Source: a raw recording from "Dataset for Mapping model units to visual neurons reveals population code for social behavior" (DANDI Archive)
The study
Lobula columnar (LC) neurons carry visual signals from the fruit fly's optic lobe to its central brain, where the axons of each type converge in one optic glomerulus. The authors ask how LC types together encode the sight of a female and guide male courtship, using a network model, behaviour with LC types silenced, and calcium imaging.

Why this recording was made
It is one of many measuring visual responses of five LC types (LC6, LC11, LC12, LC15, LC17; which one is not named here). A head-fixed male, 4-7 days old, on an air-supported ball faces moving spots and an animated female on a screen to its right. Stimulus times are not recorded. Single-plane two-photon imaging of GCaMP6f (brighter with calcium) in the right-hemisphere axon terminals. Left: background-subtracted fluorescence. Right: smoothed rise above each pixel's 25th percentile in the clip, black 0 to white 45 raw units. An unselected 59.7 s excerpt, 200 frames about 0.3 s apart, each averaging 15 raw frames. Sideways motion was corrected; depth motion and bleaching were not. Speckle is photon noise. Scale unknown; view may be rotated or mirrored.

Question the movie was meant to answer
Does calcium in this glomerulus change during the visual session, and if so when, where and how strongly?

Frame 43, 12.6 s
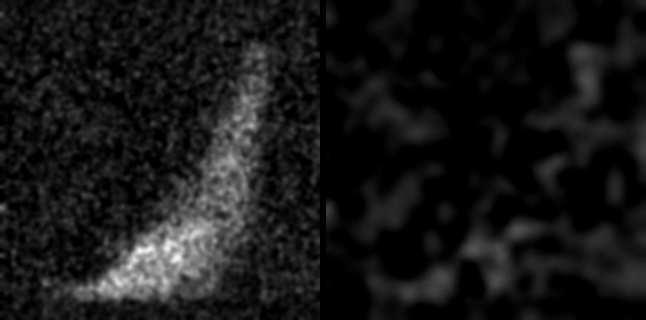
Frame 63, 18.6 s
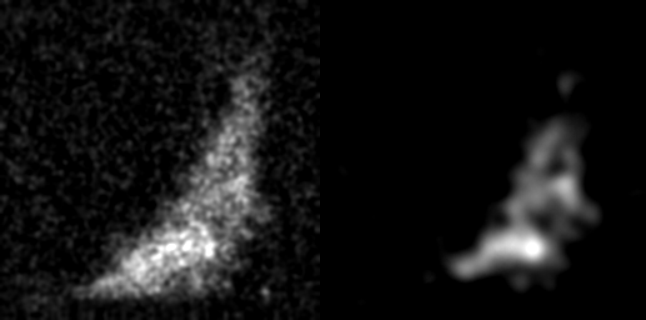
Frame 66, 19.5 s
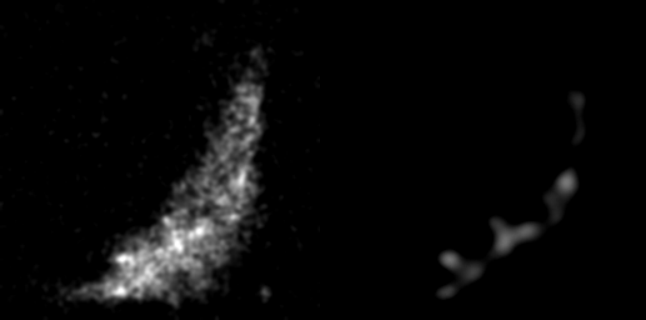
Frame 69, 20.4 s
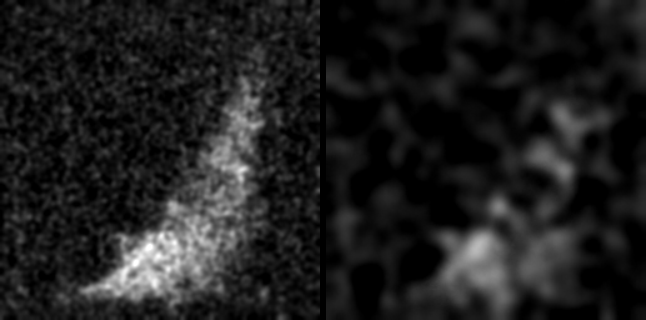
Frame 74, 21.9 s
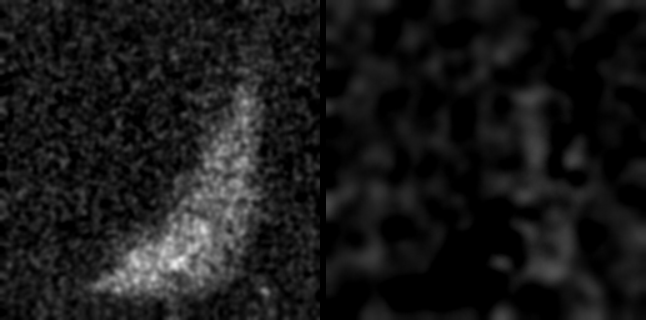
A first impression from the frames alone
A spatially distinct axon response begins as the surround light ramps down. Seen: from 18.3 s the surround darkens gradually while GCaMP6f rises in the axons. The rise fills a curved band near the arm base and takes the arm about 40% above rest. The compact site that leads most other events does not lead here. Stray light or a falling offset would lower the axon signal, so neither can produce the rise. Inference: the axons may be responding to a growing dark object on the screen, with a different subset of the population recruited than in the other broad rises. The brain was slightly displaced at 18.3-18.9 s, so some of the pattern could come from a changed plane.

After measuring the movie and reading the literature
Growing dark stimulus lights up different axon patches
During one roughly two-second darkening, probably a growing dark spot on the screen, a fly's visual nerve endings brightened, and for part of it in a band of patches unlike those in the movie's three other large responses; an earlier, shallower darkening did not do this, and no other recording showed a clear equivalent.

Lobula columnar neurons of one type send their axons into one glomerulus, and the source study sums that glomerulus into one trace. The first reader saw the axons brighten in an unusual pattern while the surround darkened. The brightening and the darkening are real; part of the pattern is not what it seemed.

What cannot be tested comes first. There is no stimulus log, and this fly's other presentations lie outside the excerpt, so the cause is inferred. One test came out against the finding: the outer-flank pattern of frames 62-63 looks like ordinary brain displacement (r 0.71-0.75 with similarly shifted rest frames). I no longer claim that activity moves from flank to band.

What remains is one event. Over about 2 s the whole field darkens, then recovers within a frame. The axons rise against it: a patch in the curved band gains about 40 raw units on 84 with no correction, and with the background removed the arm base reaches about 1.4 and the arm about 1.3 times rest. In frames 64-66 the map is unrelated to all three other large rises (r -0.05 to 0.03), which resemble one another at 0.66-0.80. Had the usual map been present, at least 0.82 was expected. The compact site that is strong elsewhere stays near rest until the ramp ends. Displacement explains little of this band (r 0.17-0.25, and 0.03-0.11 for frames 65-66), but a depth movement without sideways shift remains possible.

The likely cause is a growing black spot. The Methods describe spots that enlarge linearly and fast looms, shown with blue light close to the green detection band. Similar darkenings occur in four of five other movies. Axons clearly rise in 4 of 10 of them, weakly in 2, and not at all in 4, all from one movie. In this movie 1 of 2 ramps gave a rise; the shallower one did not. That fits cell types and stimuli that differ, but also leaves room for coincidence.

The distinct map did not repeat. In none of three other movies with rises was there a strong map unlike the other events. It is a single case in one fly of unknown LC type.

Looming responses of LC cells are established. The nearest work imaged boutons with different receptive fields inside the LC6 glomerulus, so a large spot recruiting other axons than other stimuli is expected. What is left as new is one example, worth checking against the stimulus log and repeats, and no more.

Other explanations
(1) Displacement or plane change makes the map. For frames 62-63: favoured for the map shape, about 0.7 (r 0.71-0.75 with displaced rest frames). For frames 64-66: about 0.25; against it, r 0.17-0.25 (0.03-0.11 for 65-66), shifts below 1 px in 65-66, and no shift-matched rest frame above 1.22 in the band. A depth move that leaves no sideways shift cannot be excluded. For the rise in brightness itself: about 0.07.
(2) Falling offset or display artefact: below 0.02 for the rise (uncorrected band rises). It hides part of the rise in the right panel in 64-68.
(3) Coincidence with a spontaneous or locomotion-linked event: about 0.13. For: 3 comparable rises in this clip without a ramp, and 4 of 10 darkenings elsewhere with no rise. Against: onset within 0.6 s here and clear rises in 4 of 10 elsewhere. Ball data not available here.
(4) A fictive-female sequence rather than a spot: about 0.1; those last 10 s in 30 s blocks.
(5) Usual map plus noise: below 0.03 (expected r at least 0.82, observed -0.01).

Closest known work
Nearest: PMC7744102 (opened by search terms). Same: GCaMP6f imaging of putative LC6 boutons in one glomerulus, about 30% with focal receptive fields no wider than about 20 deg, so different stimuli should light different spots; EM shows axons largely mixed with coarse residual order. Differs, and what is left as new: one growing-dark event with a band uncorrelated with the movie's other large rises. PMC9849133 (opened): axon topography in some LC/LPLC types, none seen in 12 of 20; anatomy rather than calcium maps in the passages read. PMC5293491 (opened): LC6 and LC16 respond to looms; most LC terminals spread through the glomerulus. PMC9651947 (opened): whole-glomerulus signals. PMC11136655 (source, opened in parts): same stimuli, summed signals.

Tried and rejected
Withdrawn after the last check: an ordered outer-flank-to-band shift. Rejected: offset artefact, photon noise, usual map plus noise, clipping inside tissue (at most 0.6% of pixels). Went against or weakened the reading: removing displacement modes cut the agreement among the three other events from 0.66-0.80 to 0.29-0.50, so part of their shared map is removed too; frames 64-66 keep a weak displacement component (0.17-0.25); no band in the first ramp; no rise in rec_16055775, 0 of 4; loom/ramp maps elsewhere match other events at 0.31-0.78 (rec_16055781), 0.68-0.95 (rec_16055769 step), 0.49-0.80 (rec_16055773), and the weak rec_16055769 ramp (r -0.03 to 0.25) cannot be judged. In a check a template from frames 64-66 after mode removal reached about 0.4 near 35.7 s, a displaced frame; the raw 65-66 template does not. Offsets in clipped frames are estimates. A check failed and was rerun as 14. Not blind: Methods were seen in a check before the other movies.
RAW PROCESSING: 15-frame averaging can mix brief displacements within a frame; rigid correction leaves depth motion; edges are mirrored but the band is central; subtraction and fixed contrast clip the background; the right panel understates the rise. Averaging with depth motion could produce part of the map, but not the uncorrected rise on its own. The excerpt is 3,000 of 111,208 raw frames, so repeats in this fly were not seen.

